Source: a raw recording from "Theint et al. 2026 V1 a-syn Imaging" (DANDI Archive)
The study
The authors inject primary visual cortex (V1) of Thy1-jRGECO1a mice with alpha-synuclein pre-formed fibrils, which seed aggregates like those in Lewy body dementias, or with a control solution, and image the awake mice through a cranial window over the following months.

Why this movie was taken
It is one of many recordings of spontaneous or visually evoked activity, not chosen for what it shows. Mouse 284, awake and head-fixed, 2 months after injection; the file does not say which injection it got. Two-photon imaging of upper-layer V1. jRGECO1a brightens in neurons and their processes when they fire; it does not report aggregates. Left: fluorescence, fixed contrast. Right: same field, rise above each pixel's 30th percentile in the clip (dF/F, black 0%, white +91%); its faint flickering grain is photon noise. By protocol, gratings in one of 8 directions were shown to the opposite eye for 1 s, with 3 s of gray between; onsets and directions are not in the file. Each frame averages 4 raw frames (10 Hz), so 0.4 s per frame, 59.6 s in all, an excerpt of a longer recording. Pixels 1.1 µm. Sideways motion was aligned; depth motion and bleaching were not corrected.

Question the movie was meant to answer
Which neurons change fluorescence while gratings are shown, when, and how strongly?

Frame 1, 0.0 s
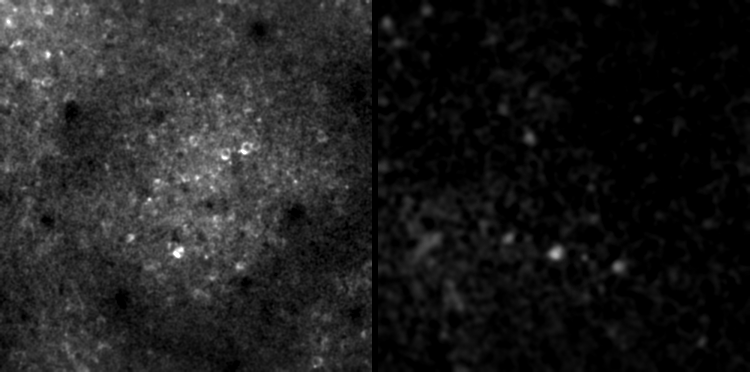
Upper-layer V1 of this awake mouse is in a sparse, low-activity state as the clip opens: one neuron is clearly above its own baseline, two or three others are more weakly so, and most visible cells are near theirs. The field holds cell bodies, probably excitatory pyramidal cells given the Thy1 promoter, within a felt of dendrites and axons (neuropil). Several somata appear as rings because jRGECO1a fills the cytoplasm but is largely kept out of the nucleus; the large dark round gaps are probably blood vessels.

When a neuron spikes, voltage-gated channels admit calcium, which binds the indicator and brightens it. In other Thy1-jRGECO1a mice the signal halves in only about 0.11–0.18 s after a grating response peaks (PMC6181368), so the strongest cell has probably fired within the last half second or so. A bright ring in raw fluorescence need not be active: the conspicuous ringed pair near the centre shows little rise, so its brightness probably reflects expression or resting calcium. Neuropil is faintly raised to one side of the active cells, perhaps from shared input.

Gratings should recruit neurons tuned to their direction, but without onset times these responses cannot yet be separated from spontaneous firing. Nor does this frame reveal whether fibrils were injected.

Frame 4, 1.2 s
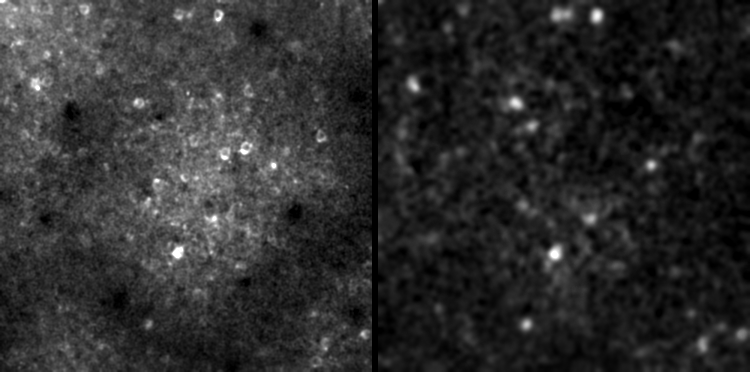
The network moves from sparse firing to broader recruitment, with about ten neurons now above baseline, scattered among quiet ones. They join in sequence: a soma at the upper edge rises by 0.4 s and stays high, others appear by 0.8 s, and several more, including two neighbours in the upper middle, become bright only at 1.2 s. The initially strongest neuron dims by 0.4 s, then climbs above its starting level, so it probably fired a fresh burst as its earlier calcium was being cleared. Another early cell fades without recovering.

Neuropil also brightens faintly across much of the field, consistent with many axons and dendrites sharing input, although a small depth shift could contribute. Staggered rises and opposite changes in different cells make that a poor explanation for the whole pattern. A grating could be driving similarly tuned neurons, but arousal or spontaneous activity could too. The central ringed pair still shows little rise, supporting the earlier reading.

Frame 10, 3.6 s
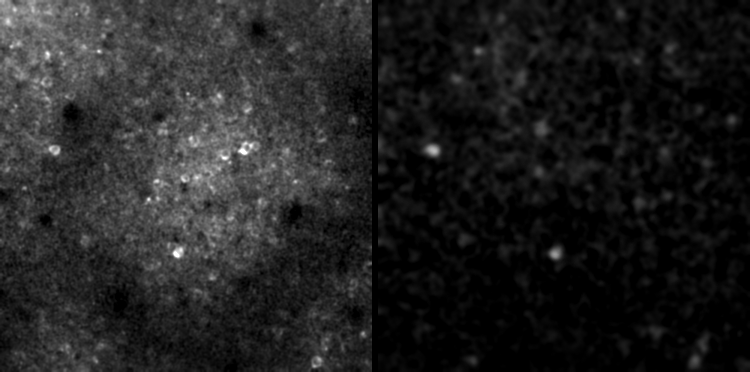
The network returns to sparse firing: most neurons active at 1.2 s have fallen steeply by 1.6 s, and neuropil dims with them, as expected if shared drive stopped and calcium was pumped out of the cytoplasm. A more than halving within 0.4 s is well within the reach of jRGECO1a in these mice. The strongest neuron instead stays high until 2.0 s before fading to a weaker, steady elevation. It probably kept spiking after the others stopped, then continued at a lower rate.

Different cells then take brief turns. A left-margin neuron flares at 1.6 s as the others fall, a neuron touching the brighter member of the central ringed pair peaks at 2.8 s and fades, and a soma on the left flank, weakly raised around 2.0 s, flares at 3.6 s. Such uncoordinated transients look more like spontaneous firing than another shared response. The earlier burst could fit a roughly 1 s grating, but one episode cannot establish that. The brighter ringed cell itself rises slightly at 2.4 s, so it is not wholly silent.

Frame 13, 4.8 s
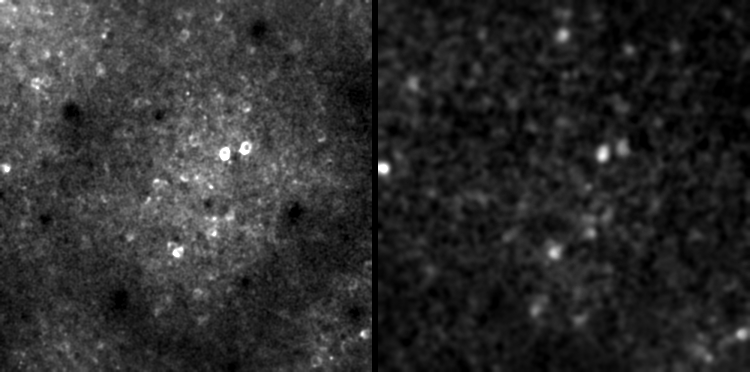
The network is recruited again, after falling to its quietest point so far at 4.0 s, when the neuropil is dim and the left-flank soma is fading. At 4.4 s neuropil brightens and scattered somata rise together. By 4.8 s a neuron at the left margin and the dimmer member of the central ringed pair are strongest, while two upper neurons have already faded, so firing differs from cell to cell. The persistently active neuron below the centre stays raised throughout. The upper-edge neuron that led the first episode rises only weakly, so the two episodes are carried by different cells.

This rise begins 4 s after the first one, matching the grating cycle, so visual drive is now more plausible; two episodes still cannot rule out arousal or spontaneous activity. The large vessels stay dark while the neuropil between them brightens by roughly a tenth, so the field-wide rise comes from labelled processes rather than stray light.

The ringed pair's earlier weak signals do not mean unresponsive cells: both members now rise, the dimmer one strongly.

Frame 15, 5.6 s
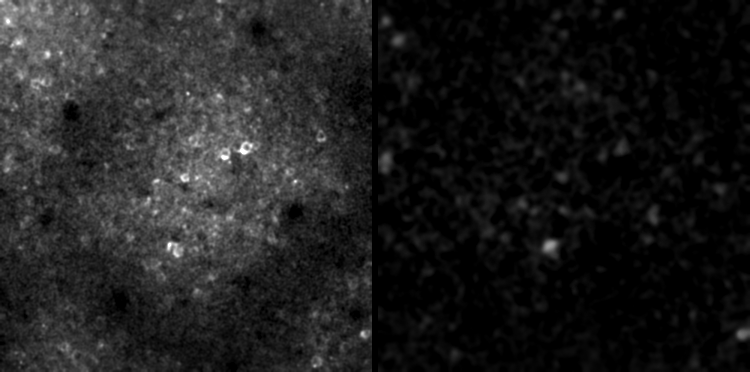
The second recruitment ends much as the first did: neurons hand activity over briefly, then nearly all fall together. By 5.2 s the left-margin neuron and the dimmer ringed cell are already fading, while the brighter ringed cell reaches its strongest rise so far and a soma near the lower right margin peaks. The adjacent ringed cells thus peak in succession, so each probably follows its own spiking rather than one shared neuropil signal.

By 5.6 s both ringed cells are close to baseline and neuropil is dark, consistent with shared drive ending. The brighter cell loses about five sixths of its rise within 0.4 s, which is what a half-decay of 0.11–0.18 s predicts for Thy1-jRGECO1a mice (PMC6181368), so its spiking probably stopped abruptly. Both rings stay in view as they dim. The neuron below the centre has weakened too; what remains bright there has passed to a cell adjoining it.

This drop comes 4 s after the one at 1.6 s, strengthening the case for grating drive, although stimulus-linked movement could share that timing.

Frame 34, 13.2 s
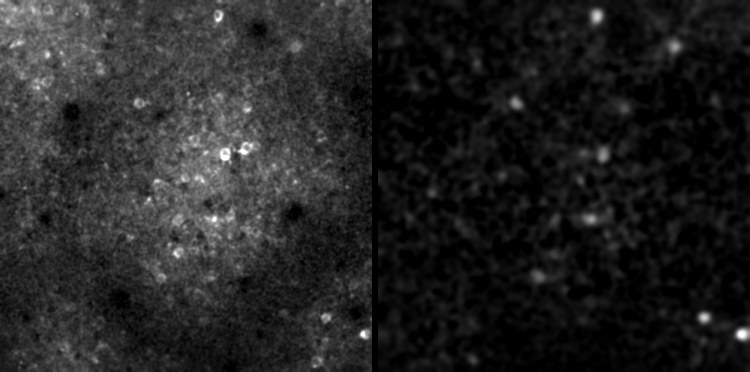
Network activity rises and falls twice more, each time near its 4 s mark. The field reaches its darkest point so far at 6.0 s, and the neuron below the centre is near baseline by 6.8 s, so its long firing was a prolonged bout, not a permanent elevation. At 8.4 s the upper-edge neuron and neuropil rise; the dimmer ringed cell then fires its strongest response yet at 8.8–9.2 s, and the brighter one takes over at 9.6 s with an upper-right soma. Most of that signal is gone by 10.8 s, probably because spiking stopped and calcium was cleared.

The ringed pair repeats the succession of 4.8–5.2 s, dimmer cell first, which again argues for cell-specific input or tuning.

After isolated activity at 11.2–12.0 s, the upper-edge and lower-right-margin neurons rise together at 12.4 s, and about eight neurons are active at 13.2 s with only weak neuropil. Both of these neurons join both episodes. Onsets at 0.4, 4.4, 8.4 and 12.4 s now fit the grating cycle well. Changing grating directions could select the different cells, though spontaneous firing is mixed in.

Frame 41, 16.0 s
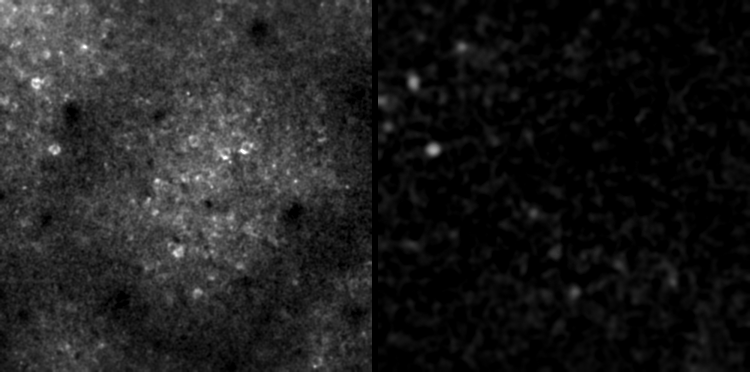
The network winds down in a staggered relay rather than one sharp stop. By 13.6 s the dimmer ringed cell is back near baseline, while an elongated structure below the pair holds until 14.0 s. The neuron below the centre, which fired through the opening seconds, starts again at 13.6 s, peaks at 14.0 s and largely fades by 14.4 s. A compact spot beside the ringed pair, bright from 13.6 to 14.4 s, is smaller than the somata, so it is probably a dendrite or the edge of a cell mostly out of plane.

By 15.2 s most of the field is near baseline, as expected if shared drive had ended and calcium was being cleared. Two left-side neurons remain active: a margin cell, different from the one that fired at 4.8 s, fades by 16.0 s, while the flank cell strengthens as an upper-left soma joins. This sparse activity falls in the lull predicted by the 4 s rhythm, so it is probably spontaneous.

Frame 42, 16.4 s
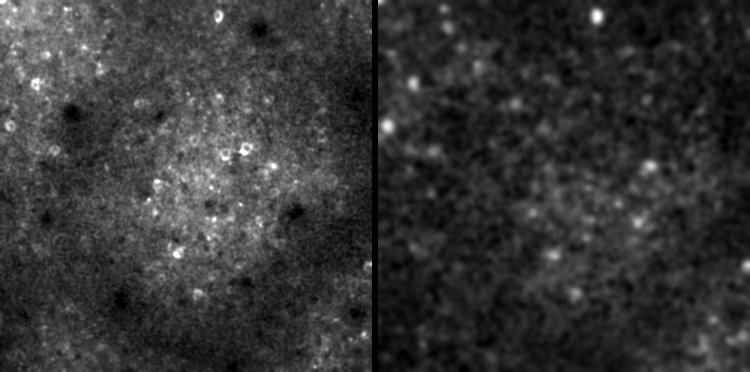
The network is recruited again within one 0.4 s step, more widely than in any earlier episode: neuropil brightens across most of the field, most evidently around the centre and toward the lower right corner, as scattered somata rise with it. The upper-edge neuron from the first episode and the left-margin cell that was active at 15.2 s are strongest, joined by cells just beyond the ringed pair, below it and at the right margin. This onset comes exactly 12 s after the one at 4.4 s, again fitting the 4 s grating cycle, though linked movement or arousal could share it.

The left-margin cell brightened at 15.2 s, dimmed at 16.0 s and now brightens again, so it probably fires twice, once in the lull and once with the shared drive. The left-flank neuron goes the other way, beginning to decline while the rest of the network joins. Both ringed cells keep their outlines with modest signals, the dimmer one barely raised. The episode is therefore selective: strong shared input reaches the neuropil, yet many somata do not fire to it.

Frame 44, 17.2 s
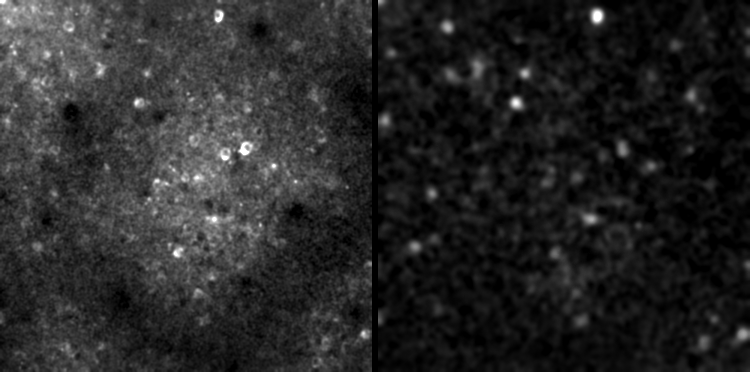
The shared drive fades while individual neurons keep firing. Neuropil stays raised around the centre at 16.8 s, then darkens across most of the field by 17.2 s, yet the upper-edge neuron remains strong throughout, probably through continued spiking, since its signal would otherwise have halved more than once. A soma above and left of the ringed pair climbs through all three time points to become the next strongest, and one below the pair brightens late. Such staggered rises fit differences in input or tuning; a uniform field-wide brightness change would not produce them. Cells just beyond and below the pair decline more gradually, and the brighter ringed cell rises modestly.

The left-margin cell more than halves by 16.8 s and continues down, as expected once its spikes stop; its ring is lost in the surrounding neuropil because the cell is dim at rest.

Neuropil elevation lasting about a second is compatible with a 1 s grating, and its course of two bright time points followed by a half-sized one matches the episode at 4.4–5.2 s.

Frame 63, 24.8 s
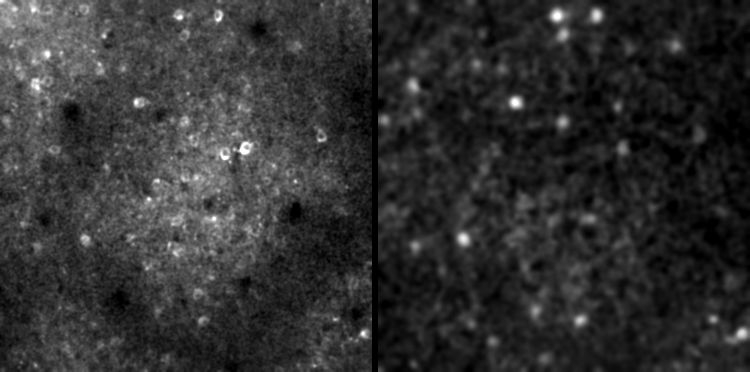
The network falls nearly silent, recovers weakly, then is widely recruited again. At 18.0 s the left-flank neuron fires strongly amid dark neuropil and fades by 19.6 s. A modest neuropil rise follows at 20.4–21.2 s, in which most somata are weak but the neuron above and left of the ringed pair becomes strong at 21.2 s and the brighter ringed cell at 21.6 s; then the field quietens. At 23.6–24.0 s a lower neuron fires a strong, solitary transient, largely gone by 24.8 s, probably spontaneous.

By 24.8 s neuropil brightens broadly. The upper-edge neuron and the one above and left of the ringed pair, both strong at 17.2 s, return, with the upper-edge cell's neighbour and a lower-left neuron.

Both rises fit the 4 s cycle; the weaker one could be a grating direction few visible cells prefer. The upper-edge neuron was weak in it, as it was at 4.4–5.2 s, 16 s earlier. If eight directions run in fixed order, those two times would share one orientation, so this cell may respond to most orientations but not that one.

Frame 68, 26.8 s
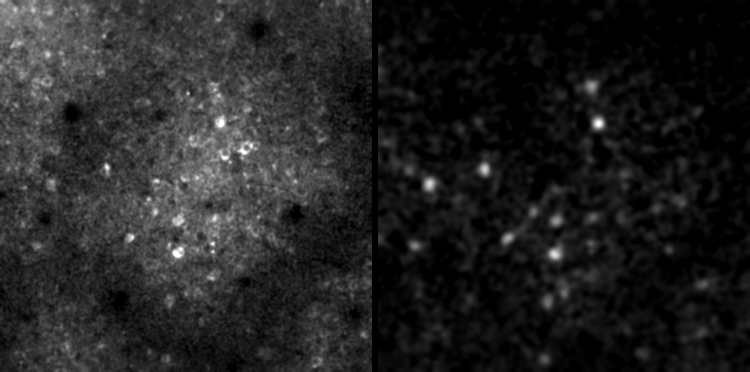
Activity passes from the recruited upper neurons to a different, more local group lower in the field. The neuron above and left of the ringed pair peaks at 25.2 s and has halved by 25.6 s, while the brighter ringed cell surges at 25.2–25.6 s, then falls as neuropil dims. At 26.0 s three somata below and left of the pair are strongly raised, with nearby neuropil. They persist in part as a soma above the pair and two left-side structures strengthen by 26.8 s.

This second wave begins about 2 s into the cycle, between the expected grating responses, so it is probably spontaneous or an offset response. The upper-edge and lower-right-margin neurons lose most of their signal within the same 0.4 s step; calcium clearance in these mice is fast enough for that, so the handover probably reflects one group stopping as another starts.

By 26.8 s a thin process is visible running from one lower soma up toward the centre. It is probably that cell's dendrite, with calcium entering as spikes propagate back into it, though its connection to that soma is unproven.

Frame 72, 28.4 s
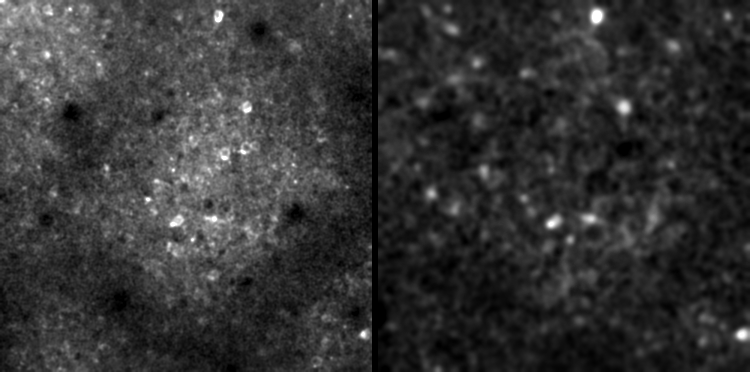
The network falls quiet, then widespread drive returns in one 0.4 s step. By 27.2 s nearly all the raised somata and the thin process have dimmed. A lower soma fades in stages, as expected if its spiking tapers off while calcium is cleared. An upper-left neuron, already raised at 25.6–26.0 s, flares again at 27.2 s almost alone, so this is probably a spontaneous burst. From 27.6 s another lower soma stays raised, so its activity precedes the recruitment.

At 28.4 s neuropil brightens across the field, with the upper-edge neuron strongest and cells above the ringed pair and at the lower-right margin joining. This comes 12 s after the 16.4 s onset, strengthening the case for grating drive.

The brighter ringed cell, which surged in the previous cycle, now sits about a tenth below its usual brightness while the neuropil around it is raised. It may simply be silent after its burst, or suppressed while its neighbours respond; a slight local change of focus cannot be excluded. Its dimmer partner rises only a little.

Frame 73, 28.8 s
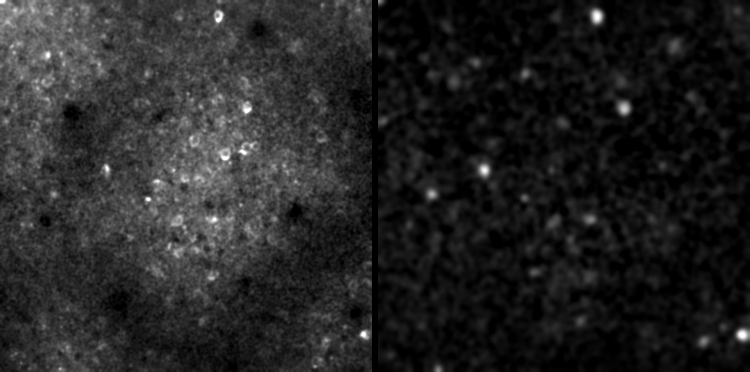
The shared drive drops sharply within one 0.4 s step while a few neurons stay active. Neuropil darkens across nearly the whole field, yet the upper-edge neuron, the one above the ringed pair and the lower-right-margin cell dim little, so they probably kept firing, because calcium left from earlier spikes would have been mostly cleared. The lower soma that was active before the recruitment falls steeply, its ring still visible, and its neighbour declines more gently.

A compact structure on the left, between the flank and the ringed pair, instead climbs to become one of the strongest signals. It was also raised at 26.4–26.8 s, and it is smaller than most somata, so it may be a dendrite or the cap of a cell. The left-flank neuron that fired in earlier lulls is silent here.

The neuropil loss comes sooner than in the 16.4 s and 24.8 s episodes, when it stayed high for two time points. The grating may have begun earlier within the preceding step, or this direction may have evoked a briefer response.

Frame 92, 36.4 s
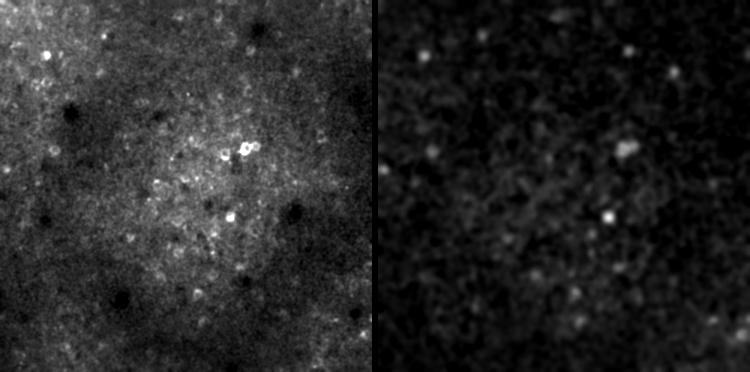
V1 swings from a near-silent state to two broad recruitments carried by different neurons. By 30.0 s neuropil and almost every soma are at or below baseline, as low as at 6.0 s. Bright and dim tissue lose a similar tenth of their light, so part of that dip may be optical or vascular rather than lost firing. The neuron touching the brighter ringed cell then fires alone at 30.4 s.

At 32.8 s neuropil is raised across the field, with the upper-edge neuron strongest again. By 34.0 s the field is dark. An upper-left neuron flares at 35.2 s, the left-flank neuron at 35.6–36.0 s and the touching neighbour at 36.0 s; falling in the expected lull, that firing is probably spontaneous.

By 36.4 s neuropil rises modestly around the centre. A soma below it is strongest, and the brighter ringed cell rises as its touching neighbour fades, while its dimmer partner stays near baseline. Its outline was as full at 35.2 s with little signal, so this is probably real firing.

Both recruitments fit the 4 s cycle. The upper-edge neuron, strong at 24.8, 28.4 and 32.8 s, is quiet at 36.4 s, as it was weak near 4.4 and 20.8 s. That 16 s spacing suggests broad tuning that spares one orientation, if directions run in fixed order.

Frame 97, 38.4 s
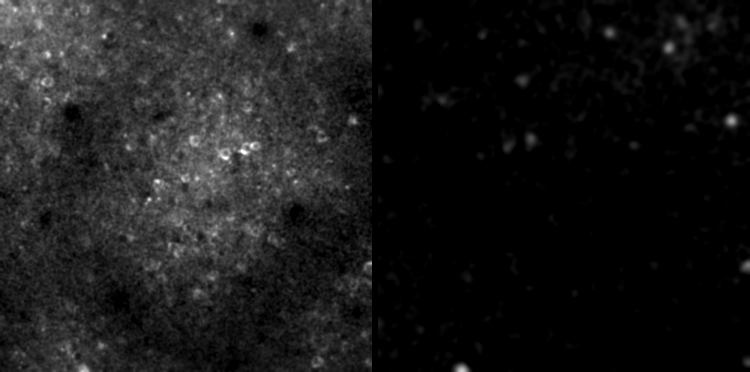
Shared drive ends while one neuron keeps building. Neuropil and the strong soma below the centre fade through 36.8 s, yet the brighter ringed cell climbs to a strong peak at 37.2 s. Its touching neighbour has already dimmed and its dimmer partner stays near baseline, so this is probably the cell's own sustained or renewed firing. The peak comes 32 s, or eight grating cycles, after the same cell's surge at 5.2 s. A response to a preferred grating, with calcium accumulating over successive spikes, would fit that spacing, though a spontaneous burst is still possible.

By 37.6 s the cell has lost nearly four fifths of its rise, its ring still in view, and the lower-right-margin cell has dimmed too. Such a fall within 0.4 s matches jRGECO1a decay in these mice, so both cells probably stopped firing.

A relay of scattered cells follows: a lower soma at 37.6 s, an upper one at 38.0 s, then others along the upper-right, right and bottom margins by 38.4 s. Neuropil is then very dark except for a faint rise toward the upper right. This falls in the expected lull, so the firing is probably spontaneous.

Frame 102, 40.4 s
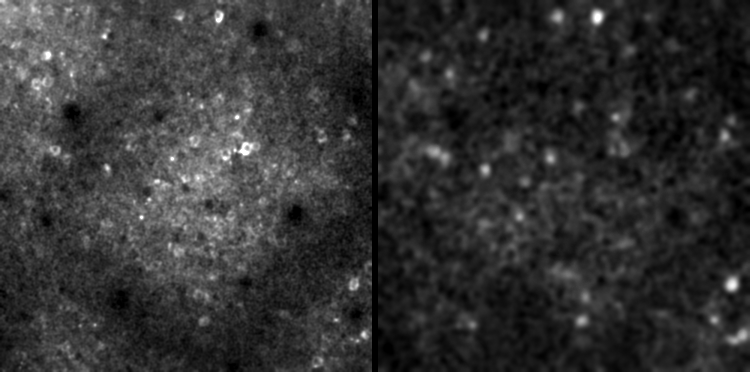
V1 stays nearly silent, then is broadly recruited within one 0.4 s step. The cell near the right margin outlasts the other scattered neurons, strong until 38.8 s and fading by 39.2 s as calcium is probably cleared, while an upper-left soma is weakly raised. At 40.0 s neuropil lifts only slightly, with a soma left of the ringed pair and a compact left-side spot brightening; both are gone or faint by 40.4 s.

By then neuropil is raised across the field, and the upper-edge neuron, its neighbour and lower-right cells are strongest. The left-flank neuron joins, so it is not confined to lulls. The onset comes 12 s after that at 28.4 s, again fitting grating drive or linked movement.

A faint outline of the upper-edge neuron is already in place before it brightens, so its strength here is probably firing by a cell that is dim at rest rather than a cell entering focus. That supports real, repeated responses. Several raised spots are smaller than somata, probably dendrites.

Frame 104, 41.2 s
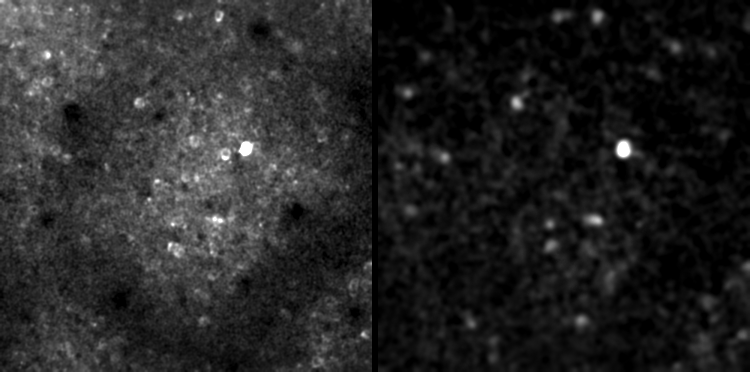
Shared drive fades while the brighter ringed cell fires what is probably a strong burst. This cell climbs from a faint rise at 40.4 s, through a moderate one at 40.8 s, to far outshine every other neuron at 41.2 s. Its partner keeps a clear ring with almost no rise, so neither shared neuropil nor defocus readily explains the surge. Calcium building over successive spikes fits. The surge falls about 32 s after the one at 9.6 s and 16 s after that at 25.2–25.6 s, the spacings expected for one direction and for its opposite if eight directions run in fixed order, so a preferred grating is now the likelier cause. The dark nucleus is hidden because the bright cytoplasm saturates the display.

Neuropil stays raised through 40.8 s and darkens by 41.2 s, as the upper-edge and lower-right neurons dim; that duration suits a 1 s grating.

The soma above and left of the pair and an elongated structure below it, probably a dendrite or soma edge, appear at 40.8 s and persist. Compact spots left of the pair fade at that same step, so different elements respond at different times within the episode.

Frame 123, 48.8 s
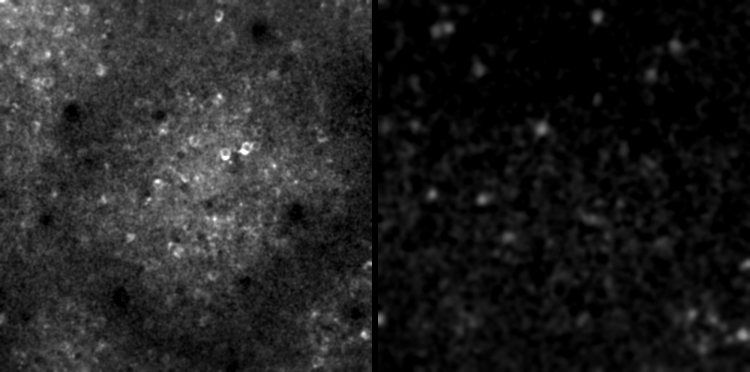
V1 goes through near-silent lulls and two recruitments, while the brighter ringed cell's burst proves transient. By 42.4 s that cell is near baseline with its dark nucleus visible again, so spiking has probably stopped and calcium been cleared; most of the field is silent too. At 44.8 s neuropil lifts weakly, the upper-edge and lower-right-margin neurons are strong, and both ringed cells rise modestly. A right-margin cell fires almost alone at 46.4 s, then a bottom-margin cell at 47.6 s, both probably spontaneous. The recruitment at 48.4–48.8 s is weaker and patchier, with raised neuropil mainly in the centre and lower field.

Both recruitments fit the 4 s cycle. At 48.4 s a left-margin neuron and an upper-left soma return that were prominent at 16.4–16.8 s, 32 s earlier, as cells with the same preferred direction would if eight directions run in fixed order.

Below the ringed pair, the elongated structure brightens with recruitments, while a separate, rounder cell beside it fires at 43.6 and 47.6 s in the lulls. The two are probably neighbours with different drive.

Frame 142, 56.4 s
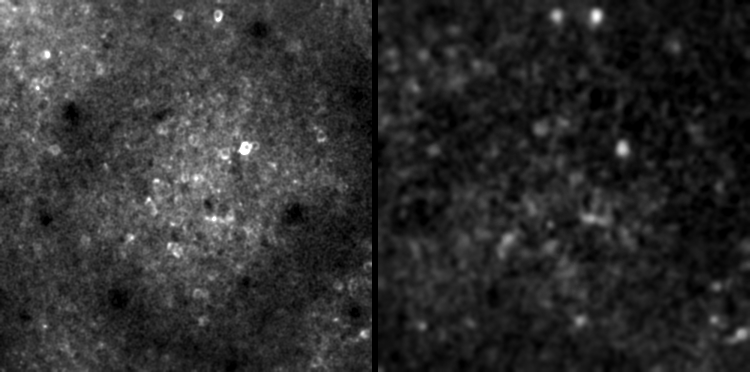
V1 completes two more rounds of recruitment and near-silence, again carried by different neurons. At 50.0 s, as the 48.8 s episode gives way, a lower soma, a right-margin cell and a bottom-margin cell, not the one that fired at 47.6 s, flare, and the brighter ringed cell is still moderately raised beside a slender raised process, probably a dendrite. The lower soma's ring remains at 51.2 s as its signal vanishes, so real firing probably dominates there; this could be a late grating response, an offset response or spontaneous activity.

Neuropil returns at 52.0–52.8 s with few strong somata, then the field is nearly black at 54.0–54.4 s. A lower neuron rises weakly at 55.2 s.

By 56.4 s the upper-edge neuron, its neighbour and the brighter ringed cell are strong, while the ringed partner stays quiet. The upper-edge neuron and its neighbour led together at 24.4–24.8 s too, 32 s earlier.

Both recruitments fit the 4 s cycle. The upper-edge neuron is weak at 52.8 s, 16 s after its silence at 36.4 s, though its ring is visible, so its selective absence looks like tuning rather than loss of focus.

